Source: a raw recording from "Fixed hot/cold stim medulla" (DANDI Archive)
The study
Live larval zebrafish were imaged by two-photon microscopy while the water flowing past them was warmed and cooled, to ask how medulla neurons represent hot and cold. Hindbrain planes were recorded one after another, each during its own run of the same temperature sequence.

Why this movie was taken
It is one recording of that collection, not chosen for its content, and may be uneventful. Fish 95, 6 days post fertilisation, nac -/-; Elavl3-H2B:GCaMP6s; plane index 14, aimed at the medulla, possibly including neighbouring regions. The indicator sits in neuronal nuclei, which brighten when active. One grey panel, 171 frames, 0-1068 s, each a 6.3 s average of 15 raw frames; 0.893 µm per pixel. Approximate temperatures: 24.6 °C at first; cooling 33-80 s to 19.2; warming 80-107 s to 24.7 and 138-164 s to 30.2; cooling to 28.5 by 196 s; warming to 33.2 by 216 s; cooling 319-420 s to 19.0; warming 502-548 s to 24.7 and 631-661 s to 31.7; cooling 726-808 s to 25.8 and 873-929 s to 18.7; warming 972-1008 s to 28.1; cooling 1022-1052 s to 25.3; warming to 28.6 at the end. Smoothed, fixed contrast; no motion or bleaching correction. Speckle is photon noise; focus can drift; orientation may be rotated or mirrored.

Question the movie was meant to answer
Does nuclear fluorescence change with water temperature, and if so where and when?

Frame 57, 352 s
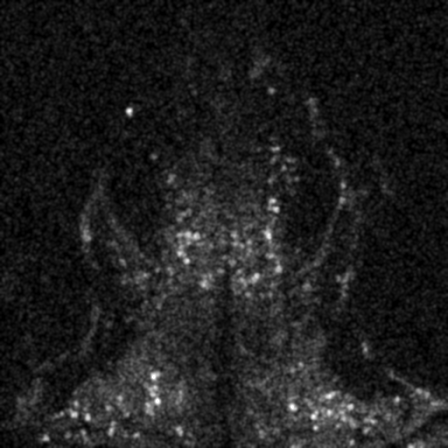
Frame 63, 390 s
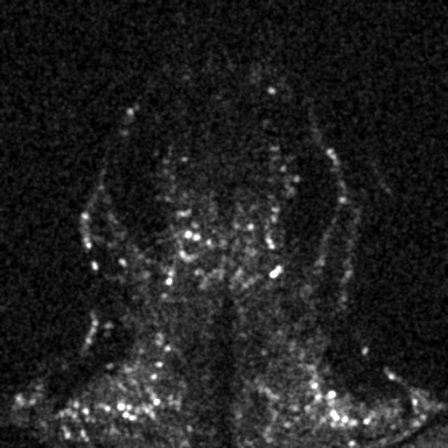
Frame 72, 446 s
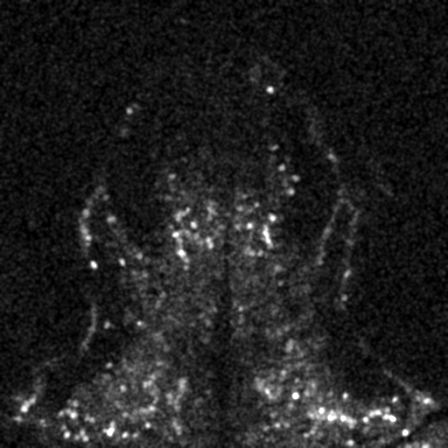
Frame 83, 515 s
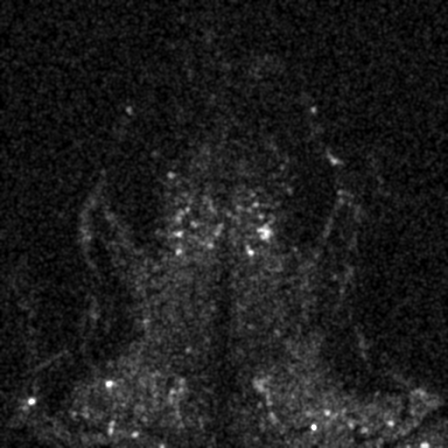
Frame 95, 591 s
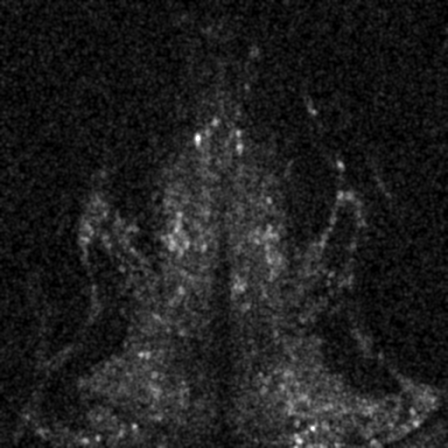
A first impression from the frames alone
A core of medulla neurons stays active in steady cold and loses signal soon after rewarming starts. Several cluster nuclei stay bright 83 s after the second ramp ends, and many again 38 s after the third. That is far longer than the seconds nuclear GCaMP6s needs to clear. Cluster signal drops by about a third by 13 s into rewarming at 515 s, with little skin-pattern change. Broad-end groups near the midline thin during the same holds. This suggests sustained cold cells beside adapting or cooling-rate cells. Slower indicator kinetics in the cold and section drift through the hold are the main rivals.

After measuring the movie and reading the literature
A few fish brainstem neurons stay on in cold
In a young zebrafish 13 of 313 measured spots in one brainstem slice stayed brighter throughout an 82-second hold at about 18.5 °C than at any milder time, but the slice also shifts with temperature, so a steady cold signal is likely rather than proven.

Needed tests that could not be run: registration to a z-stack and a calcium-insensitive nuclear marker. Neither exists here. One needed test that was run came out partly against the claim, and I put it first. The slice moves with temperature, and comparing pairs of mild-temperature periods with similarly mismatched slices gives a median of 18 and a maximum of 33 'brightened' spots in this movie, against 39 late in the cold hold. Most of the late-hold excess could therefore be section shift. An earlier single comparison, 3 against 39, was too kind.

A stricter question survives better. How many spots are brighter in each third of the second cold hold than in any mild or warm window? 13 of 313, and 12 of those 13 pass again in the third hold. Six lie among 57 midline-cluster spots, five left and one right, so a paired symmetrical core is not established. Across six movies from three fish the count is 45 of 1,988, with 39 repeating. Fish 88, with the best-matched slice, clearly beats its nulls (28 against at most 11). Plane 11 does not (44 and 44), and fish 71 and planes 3 and 5 are weak. In planes 11, 5 and 3 most spots bright late in the hold were weak early, as cells entering the plane would be.

The visible drop on rewarming is real. Cluster signal falls 24% by 510-520 s, and by about half in cells chosen in another hold. In strict spots the fall within 6-20 s ranges from 12% to 92% between movies, so an early drop is not uniform. Slow indicator clearance does not explain a flat 82 s plateau, though direct effects of temperature on the indicator remain; background rises 9-25%.

The contrast with adapting broad-end cells is not supported. It appears only while the slice moves: late/early 0.59 against 0.40 in hold 2, but 0.70 against 0.79 in hold 3. Some single spots do fade in hold 3 (14% here), with drift not excluded.

So persistence and its loss are seen; tonic cold coding is inferred, at about 0.55. Slice position explains half of the temperature regressor, and only 10 of 313 spots gain clearly from level beyond rate.

The record gives no results. The nearest opened paper, on fly cold neurons, reports steady firing in held cold (PMC9358291); zebrafish swimming depends on absolute temperature and its change (PMC12151342). What might be new is only the place: a few candidate cells in the zebrafish medulla.

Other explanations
1. Section drift makes most of it: about 0.3. For: a check nulls, a check relaxation through the hold, entering cells in planes 11, 5 and 3. Against: 39 of 45 strict spots repeat in hold 3; fish 88 exceeds its nulls.
2. Direct temperature effect on GCaMP or resting calcium: about 0.1. For: background up 9-25% in the hold. Against: few spots rise strongly and some fall; not testable without an insensitive marker.
3. Slow indicator: about 0.05. Against: strict spots hold 0.35, 0.38, 0.31 over three thirds and fall to 0.16 by 6-20 s of rewarming. But the fall in that window is only 12-23% in plane 11, plane 5 and fish 88 (48-49% in the main movie and plane 3, 92% in fish 71). Warming itself may speed clearance. The 21 of 139 fast falls in the cold may be noise or drift.
4. Pure cooling-rate coding: against for these spots, temperature being nearly flat for 82 s; rate adds beyond level in 1 of 313, level beyond rate in 10, regressors collinear with section.
5. Sustained cluster beside adapting broad-end cells: not supported as regions. Individual fading spots exist in hold 3, 14% in the main movie and 2-42% elsewhere, but drift is not excluded.
6. Behaviour or arousal in the cold: not testable, no behaviour record.

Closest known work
Nearest opened: PMC9358291 (passages): Drosophila larval CIII neurons spike steadily in held cold, faster at lower temperature, besides a phasic peak. Same: tonic cold coding. Differs: insect, peripheral neurons, electrophysiology.
PMC12151342 (passages): larval zebrafish; swim initiation depends on absolute temperature and its change; mixed-selectivity neurons. The passages read show no cold hold and no medulla cold cells; its range is about 3 °C.
PMC13171105 (passages): mouse cold-selective spinal projection neurons; no long-hold result in the passages read.
Not opened: PMC9946826 (mouse cortex cool and warm cells) and PMC13742151 (mouse parabrachial cold cells).
Left as new: candidate tonic cold nuclei in the zebrafish medulla, 45 of 1,988 spots, unproven.

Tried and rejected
Single section null replaced by several nulls and an all-windows test, which weakened the case. Peripheral PC0 as depth proxy replaced by clipped texture similarity. Selection on the hold replaced by hold-3 selection and whole-movie detection. In-plane drift up to 3.2 px in sampled frames, registered out. Saturation about 0.1% of pixels late in ramp 2 and early in the hold. 6.3 s averaging, smoothing, 8-bit display and gamma (undone for measurement) cannot make an 82 s plateau, but they hide fast firing and clip the brightest spots; a single moving plane, not a projection, can create or remove spots. Single-window chance in a check: median 0-4 spots, but up to 14-44 in the worst windows.

